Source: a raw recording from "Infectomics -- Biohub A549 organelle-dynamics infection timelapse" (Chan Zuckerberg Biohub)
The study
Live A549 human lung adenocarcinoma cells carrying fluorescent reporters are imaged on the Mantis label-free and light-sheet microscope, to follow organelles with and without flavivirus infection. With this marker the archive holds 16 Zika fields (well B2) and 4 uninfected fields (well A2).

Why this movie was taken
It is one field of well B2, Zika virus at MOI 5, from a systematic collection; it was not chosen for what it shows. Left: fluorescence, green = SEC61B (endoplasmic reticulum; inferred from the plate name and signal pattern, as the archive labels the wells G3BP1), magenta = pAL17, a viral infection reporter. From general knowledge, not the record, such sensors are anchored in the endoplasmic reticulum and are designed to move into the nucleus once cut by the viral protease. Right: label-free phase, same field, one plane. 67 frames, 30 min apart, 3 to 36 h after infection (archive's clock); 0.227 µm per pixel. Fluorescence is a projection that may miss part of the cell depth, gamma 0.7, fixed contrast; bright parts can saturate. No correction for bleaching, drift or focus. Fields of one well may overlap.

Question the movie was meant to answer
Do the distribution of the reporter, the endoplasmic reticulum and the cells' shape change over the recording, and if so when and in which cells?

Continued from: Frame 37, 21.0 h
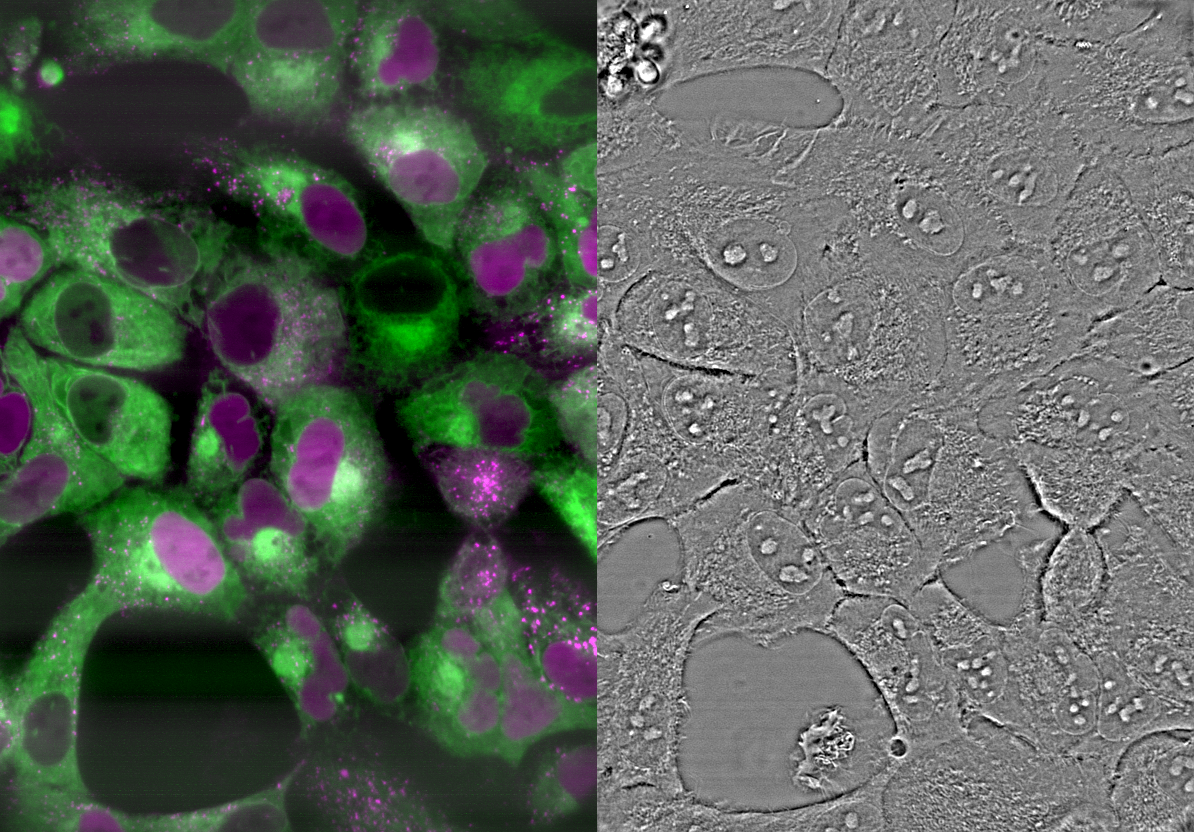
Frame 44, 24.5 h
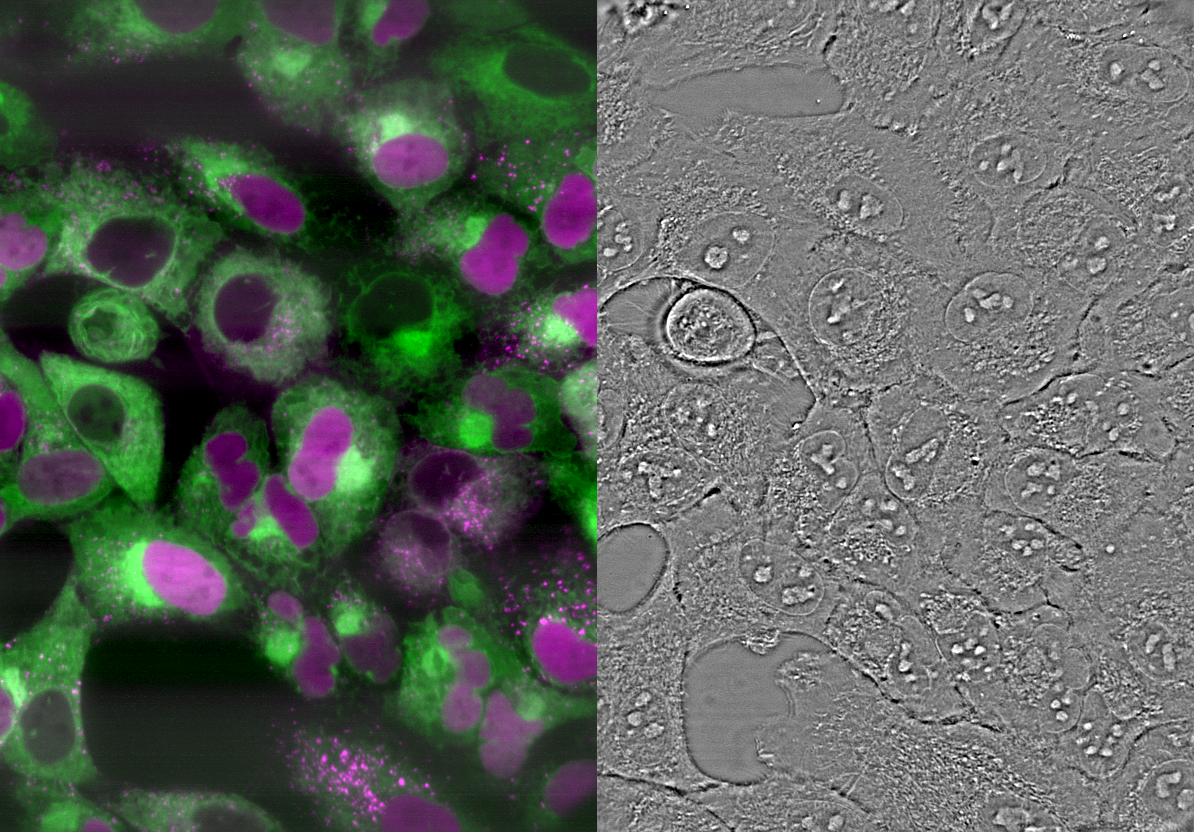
The population is splitting: some cells tighten their ER beside nuclei that keep filling with pAL17, while at least one with a reticular ER still enters mitosis. In the oval-nucleus cell, bordering the large gap, SEC61B-marked membrane broadens from a wedge into a dense crescent by 24.5 h as its nuclear reporter reaches about twice the 13 h level. The dividing cell's former neighbour rebuilds its compact body, so the loosening at 21.0 h was temporary. Toward the upper edge, a daughter of the 3.5 h division pairs a dense ER focus with a bright nucleus. Below it, a cell holds a dense focus inside its ER crescent but has almost no pAL17 in nucleus or cytoplasm; it probably lacks the reporter, so its nucleus says nothing about protease. Below the central cell, the ER ball instead loosens as the lobed nucleus lengthens.

The upper of the two ER-rich cells, spread at 23.5 h, retracts by 24.0 h and rounds by 24.5 h, its ER wrapped around an irregular clear region, probably mitotic chromosomes. The reporter-rich cell's daughters enlarge, with only modest diffuse pAL17 inside. At the large gap, a puncta-rich cell's neighbourhood advances, probably by lamellipodial spreading.

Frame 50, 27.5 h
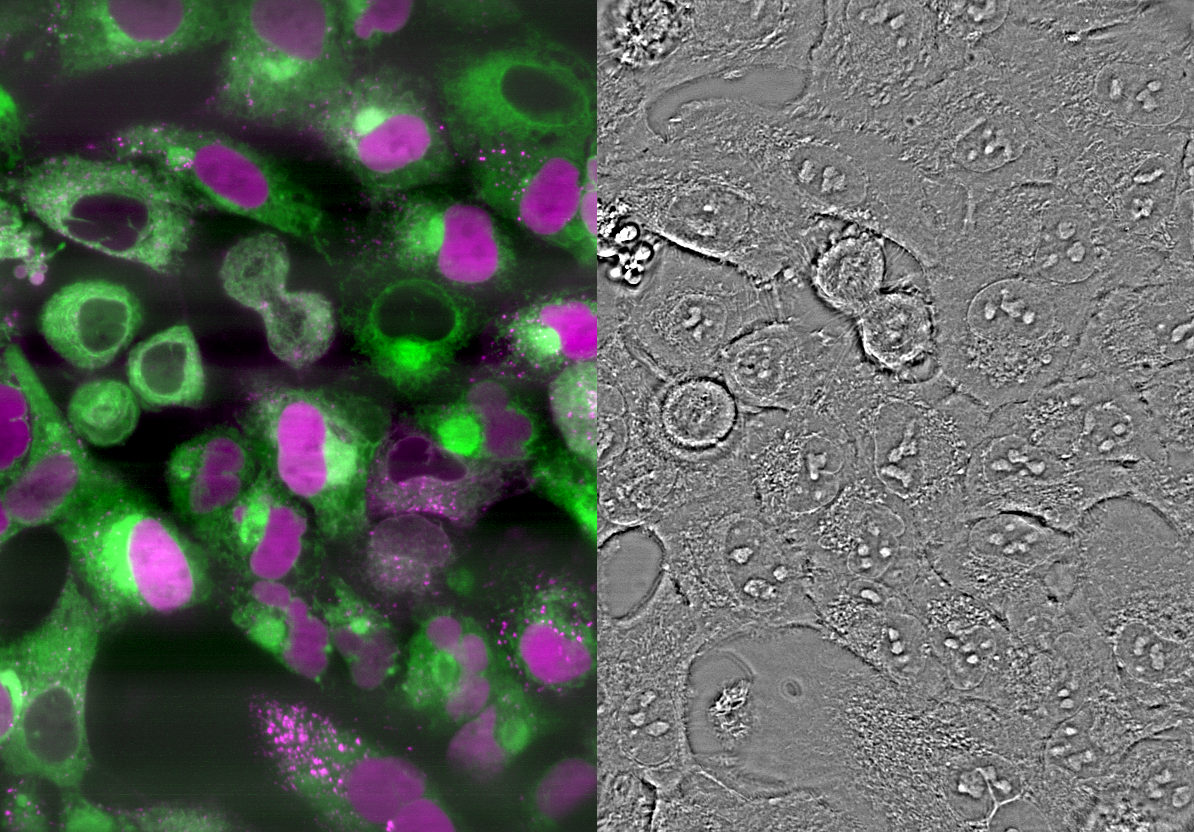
Cells that kept a reticular ER go on dividing, while those with perinuclear masses stay in interphase. The upper ER-rich cell elongates at 26.0 h and splits by 26.5 h; SEC61B outlines both nuclei again by 27.5 h, without a clear nuclear pAL17 pool, as in the mother. Its lower neighbour rounds by 25.5 h but is still undivided at 27.5 h, perhaps from delayed chromosome alignment. The pale, puncta-bearing cell beside them, whose nuclear pAL17 has faded since the first hours, loses its smooth nuclear outline at 26.5 h and by 27.5 h is two lobes joined at a narrow waist, in cytokinesis. Viral remodelling may oppose division, but three cells cannot establish that.

The central cell and the oval-nucleus cell keep their ER masses, and their nuclei fill further with pAL17, the central one to about four times its 13 h level. ER compaction and reporter therefore travel together in cells that express the sensor. The focus beneath the reporter-free nucleus persists, but that cell shows almost no pAL17 anywhere, so it does not contradict this.

At the left edge, a cell with a reporter-positive nucleus gives way to fragments from 26.5 h and round vesicles by 27.5 h, probably apoptosis, though a viral cause is unproven.

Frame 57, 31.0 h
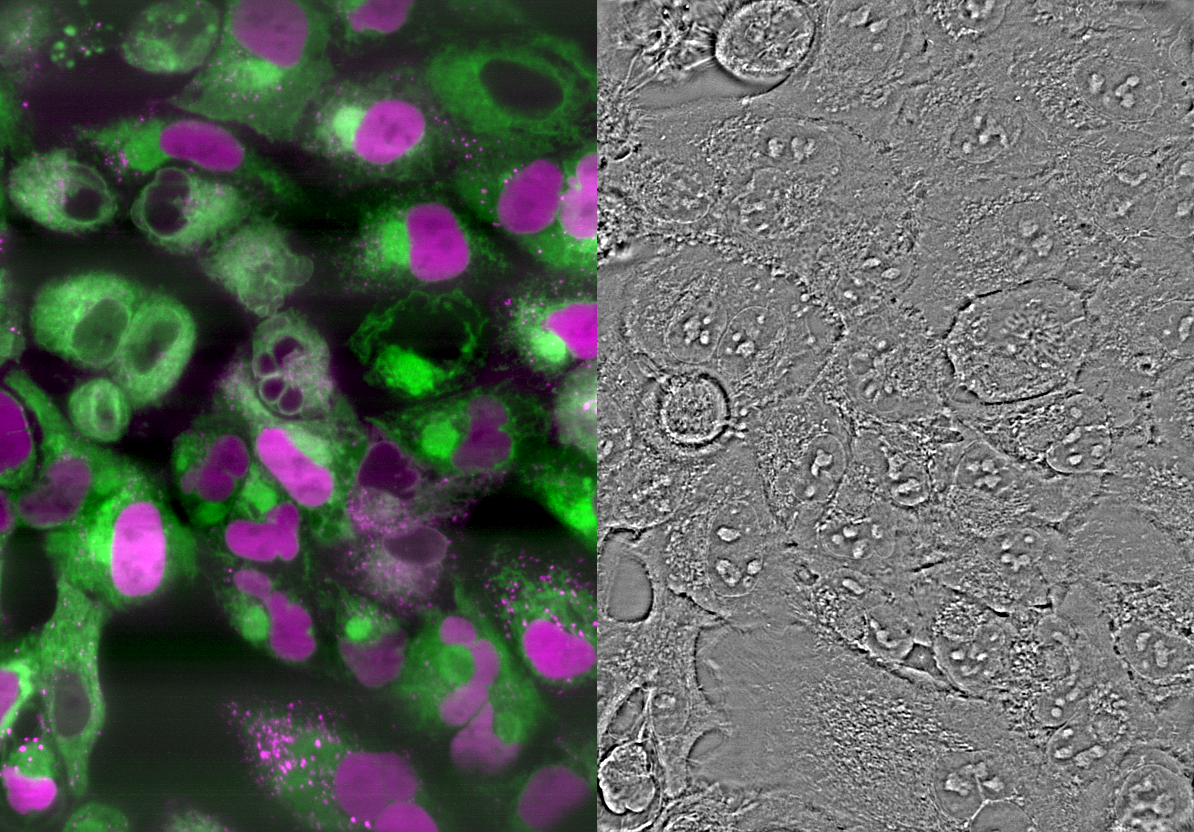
Cell division reaches a cell with a perinuclear ER mass, so compaction does not necessarily block mitotic entry. Above the reporter-rich cell's descendants, the cell that carries almost no pAL17 loses its SEC61B-marked nuclear outline by 30.0 h. By 31.0 h its nucleoli are gone, rod-like structures, probably chromosomes, fill its centre, and its ER mass persists among peripheral strands.

Mitosis is not always clean. The pale cell separates by 28.0 h, but its daughters rebuild lobed nuclei; the lower has several ER-lined compartments by 31.0 h, suggesting chromosome missegregation or faulty envelope reassembly. The lower ER-rich cell, rounded since 25.5 h, remains undivided around a slit-like clearing, suggesting mitotic delay. Uninfected fields also contain cells with several nuclear lobes, so a viral cause is doubtful for the lobing and unproven for the delay. The spread cell to their upper left forms a plate by 28.5 h and two daughters by 30.0 h.

At the large gap, the oval-nucleus cell's ER crescent loosens while nuclear pAL17 stays bright. That is what an irreversible cut would give: released reporter should stay nuclear even while membrane is remodelled.

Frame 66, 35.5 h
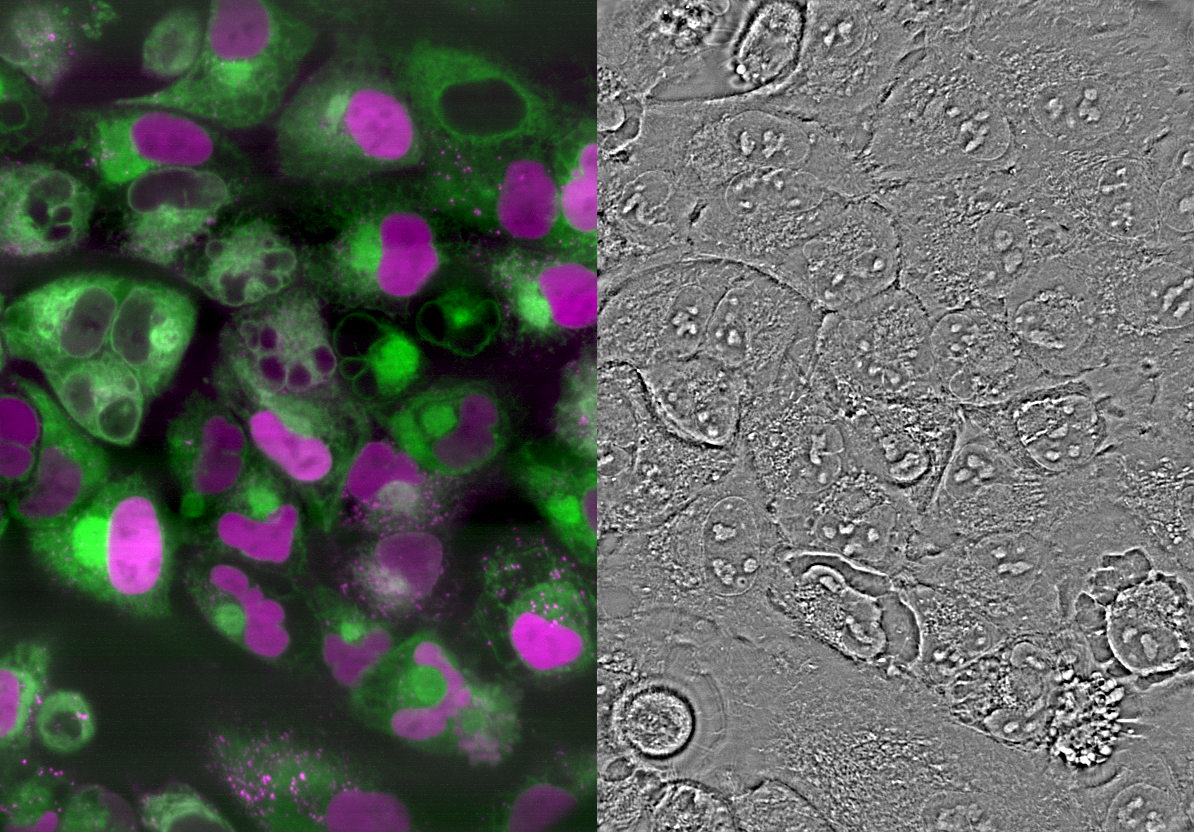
The reporter-rich cell's two daughters now join the response, the latest cells in which ER and reporter change together. In the upper one, nuclear pAL17 stays low for about 11 h after division, then climbs from about 31.5 h to roughly two and a half times that level by 35.5 h, while a perinuclear ER mass forms in both. Post-mitotic reimport should be long finished, so viral cleavage, perhaps from delayed or secondary infection, is a better fit.

The cell without visible reporter divides by 32.0 h. One daughter inherits most of the compact ER, the other keeps a small focus, so an ER mass survives mitosis. The oval-nucleus cell recondenses its ER, showing that its loosening was temporary.

The lower ER-rich cell, rounded since 25.5 h, blebs violently at 33.0 h but survives, respreading by 35.0 h with several ER-lined compartments. Mitotic slippage or failed cytokinesis is likely. Several neighbouring pale nuclei are also multilobed, suggesting missegregation.

Near the large gap, a spread cell retracts and rounds by 33.5 h, perhaps entering mitosis. Another has stayed round at the upper edge since 31.0 h. Beside the lobed nucleus at the gap's far end, a cell breaks into blebs at 35.5 h, probably apoptosis, cause unproven.

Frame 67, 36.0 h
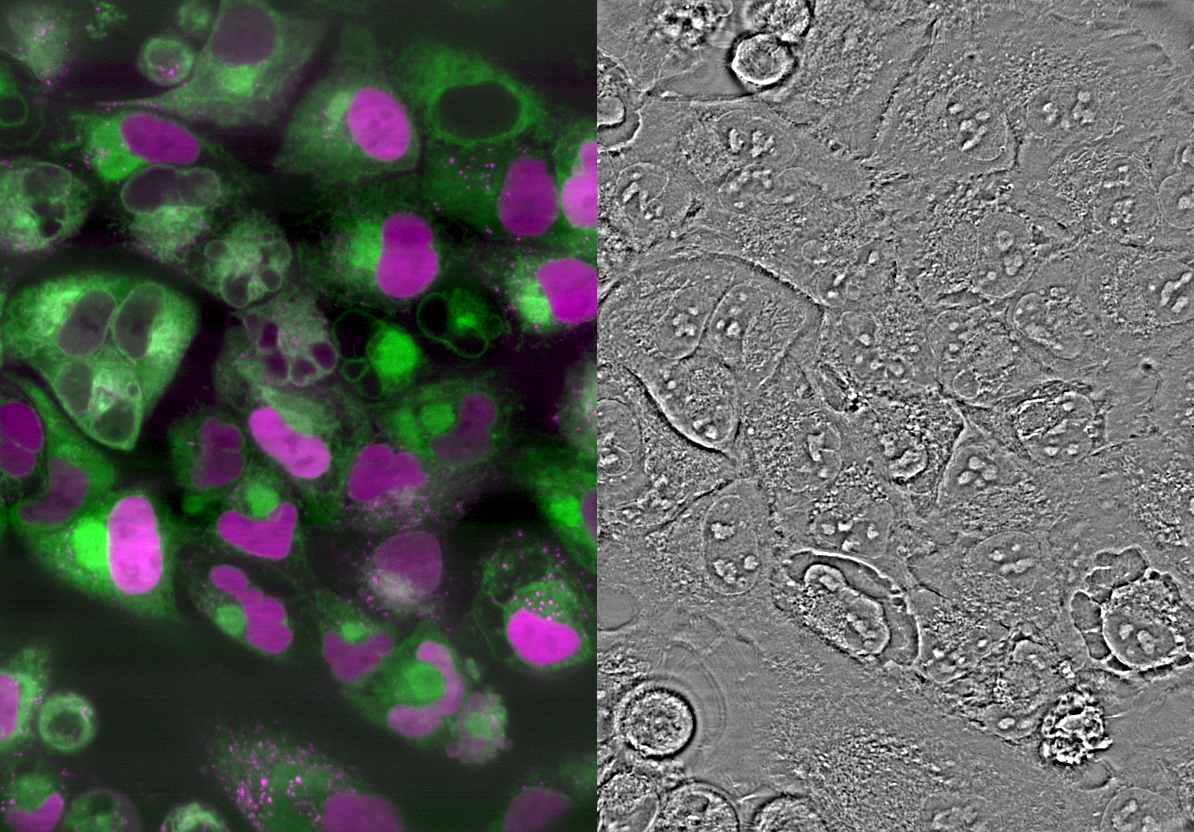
The system ends without a synchronous response: over this last half hour the perinuclear ER masses persist, nuclear pAL17 hardly changes, and multilobed nuclei keep their separate SEC61B-lined compartments. The reporter-rich cell's daughters retain both raised nuclear pAL17 and compact ER. In the lower ER-rich cell, membrane gathers into a brighter tangle between its nuclear compartments, while its upper neighbour's bright whorl loosens, so ER is still remodelling in both.

Beside the lobed nucleus at the gap's far end, the blebbing cell shrinks into a denser granular remnant, supporting apoptosis. The rounded cell near the large gap remains undivided after two and a half hours. At the upper edge, the cell that had been round since 31.0 h and oval at 35.5 h becomes two round bodies, one with SEC61B already ringing a nucleus-like clearing, so a slow division is likelier than fragmentation.

Overall, ER compaction from about 13.5 h and nuclear pAL17 rising from about 15 to 18 h in the same cells are together the best sign of Zika infection. Uninfected fields show neither: their nuclear reporter does not rise and they end without dense perinuclear masses. Division and death still drive most shape changes.

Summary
Zika makes its proteins on the ER. SEC61B follows that membrane, while pAL17 should enter the nucleus once the viral protease cuts it. Until about 13 h, the cell cycle drove most change: cells rounded, divided and respread, and soluble reporter left and re-entered nuclei as envelopes opened and closed. From about 13.5 h, interphase cells, several of them recent daughters, gathered ER into dense masses beside the nucleus. These spread through many cells by 19.0 h and persisted, with remodelling, to 36 h.

Nuclear pAL17 was present early but at baseline: it was flat or falling until about 15 h. It then rose from about 15 to 18 h in most cells that compacted their ER, reaching roughly two to four times its 13 h level by 27.5 h. Reticular, ER-rich and pale cells showed no such rise and kept entering mitosis.

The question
Yes, all three change. ER compacts from about 13.5 h, first in the central cell, then the reporter-rich cell's neighbour (14.5 h) and the small daughters around the central cell (17 to 19 h). Nuclear pAL17 climbs from about 15 h in the central cell, 16 to 18 h in the small lower daughter, the oval-nucleus cell and several others, and only after about 31.5 h in the reporter-rich cell's daughters. Shape changes mainly reflect mitosis, migration and death. The left-hand ER-rich cells show neither response through 27.5 h, though their ER brightens in places at the end. Two other infected fields show the same reporter rise; three uninfected fields do not, and end without dense ER masses, although they do contain early nuclear reporter, puncta and multilobed nuclei. Infection is therefore the likely cause of the joint ER and reporter change. One treated and one control well, and no viral stain, still prevent proof or exact infection times. The order agrees with a similar dengue sensor, whose nuclear signal rose with perinuclear ER and not in mock cells (PMC9640912).

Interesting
1. Kidney- and horseshoe-shaped nuclei cup the ER masses. In the small daughters the hollow came first, around a puncta-rich zone, and the mass later filled it. The mass may thus form in an existing niche rather than push the nucleus in. Replication compartments move independently of microtubules and actin in other work (PMC10754076), so track lamin, centrosome and NS3 together before and after the mass appears.

2. A cell with an ER mass but almost no pAL17 anywhere divided by 32.0 h, leaving most compact ER in one daughter. Replication membrane might thus be inherited unequally. Inheritance is moderately certain, viral identity uncertain, since the cell probably lacks the sensor. Track tagged viral protein through mitosis.

3. Pale cells developed several ER-lined nuclear compartments after delayed or faulty division. Zika disturbs mitosis in neural progenitors (PMC5180086), but uninfected A549 fields show multilobed nuclei too and the pale cells lack the reporter rise, so line instability or phototoxicity is at least as likely. Image chromatin and spindles in infected, uninfected and low-light cultures.

